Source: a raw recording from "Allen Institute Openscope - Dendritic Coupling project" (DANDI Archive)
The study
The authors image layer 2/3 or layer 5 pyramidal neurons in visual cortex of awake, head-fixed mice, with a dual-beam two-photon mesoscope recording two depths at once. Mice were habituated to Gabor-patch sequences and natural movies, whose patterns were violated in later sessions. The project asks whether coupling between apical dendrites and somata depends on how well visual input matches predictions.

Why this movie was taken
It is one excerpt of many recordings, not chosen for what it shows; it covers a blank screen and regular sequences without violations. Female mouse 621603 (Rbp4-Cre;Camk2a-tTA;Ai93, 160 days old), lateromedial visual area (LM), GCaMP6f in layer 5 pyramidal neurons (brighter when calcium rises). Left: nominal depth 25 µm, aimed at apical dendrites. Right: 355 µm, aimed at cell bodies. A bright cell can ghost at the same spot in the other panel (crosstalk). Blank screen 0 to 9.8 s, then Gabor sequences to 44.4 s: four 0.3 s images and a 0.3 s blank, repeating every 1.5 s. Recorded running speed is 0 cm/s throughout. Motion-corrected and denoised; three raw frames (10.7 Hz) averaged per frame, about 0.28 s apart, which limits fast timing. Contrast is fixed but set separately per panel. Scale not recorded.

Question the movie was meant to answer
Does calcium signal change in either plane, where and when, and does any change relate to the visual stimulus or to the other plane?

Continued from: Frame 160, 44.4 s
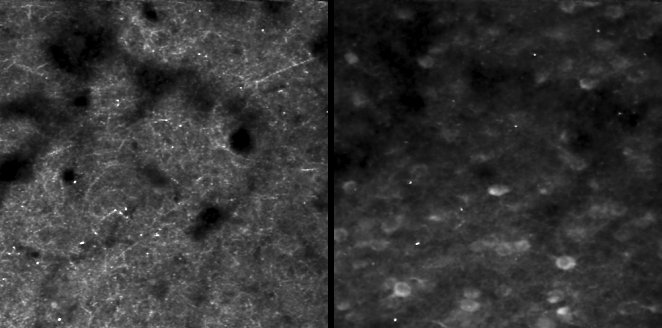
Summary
Layer 5 pyramidal neurons carry signals between deep somata and superficial tufts, by back-propagating spikes or dendritic calcium spikes; GCaMP6f reports the resulting calcium. Two kinds of activity were seen here. Individual somata and groups of tuft branches flared sparsely, from 0.6 s on the blank screen onward. Beneath them, the diffuse background of unresolved processes rose and fell together in both planes: up from 0 to about 4 s, stepping up sharply at 26.0 s, high until about 33 s, low at 35.2 s and rising again later. Tuft groups repeated. The branches lit at 1.1 to 1.7 s lit again at 6.7 s, each time with one soma in a row. Converging branches and a blurred lower-edge cell flared together at 18.7 and 22.9 s, though that cell also flared at 14.0 and 31.0 s without them. A late group lit at 26.5, 38.0 and 41.3 s and weakly at 44.1 s. Many somatic bursts (29.0, 31.3, 34.9 s) had no clear tuft event. Most single-cell transients cleared within one to two seconds.

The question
The movie answers partly. Calcium clearly changes in both planes: in scattered somata, in separated tuft branches, and in a background the two planes share. No field-wide jump marks the first Gabor, whereas another LM recording in the dataset, from a different mouse, shows a clear one. Once sequences are running, the background does tend to peak around the last image and blank, more strongly after 28 s. This exceeds what shuffled timing would usually give, but it is weak, absent from many sequences, and not found in the same mouse's posteromedial recording, so it is suggestive only. Coupling is supported by repeated pairings, but positions are laterally offset and no trunk is visible. In other work on V1, almost all tuft transients were also seen at the soma, while about 40% of somatic ones faded before the tuft [PMC6974354]; somatic events without tuft partners fit this, and unimaged parents could explain the reverse. Signals at exactly matching positions are probably crosstalk. Frame averaging hides which compartment leads.

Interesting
1. Both planes brightened across nearly the whole field at 26.0 s, with no running and no sideways image shift. Arousal or common input could raise calcium in many processes at once. The rise is clear, its cause is not: pupil and face data are not given, and a slow change of focus may add to the later level. Pupil video with a calcium-insensitive reference would test this.

2. The background of both planes, and the mid-field soma's surges beginning at 18.4, 28.8, 31.8, 38.0 and 42.7 s, favoured the end of sequences. This could reflect preference for a late image, an offset response or learned timing. Confidence is low: about 23 sequences, most without a surge. Test phase locking over many repeats, with shuffled image order and variable blanks.

3. The late tuft group rose with a dim, broad soma near the edge at 26.5, 38.0 to 38.3, 41.3 and 44.4 s, but part of it lit without that soma at 42.7 s. They could be one neuron, or several sharing drive. Identity is uncertain. Sparse labelling, trunk tracing and volumetric imaging, followed by blocking feedback input to layer 1, could distinguish these.

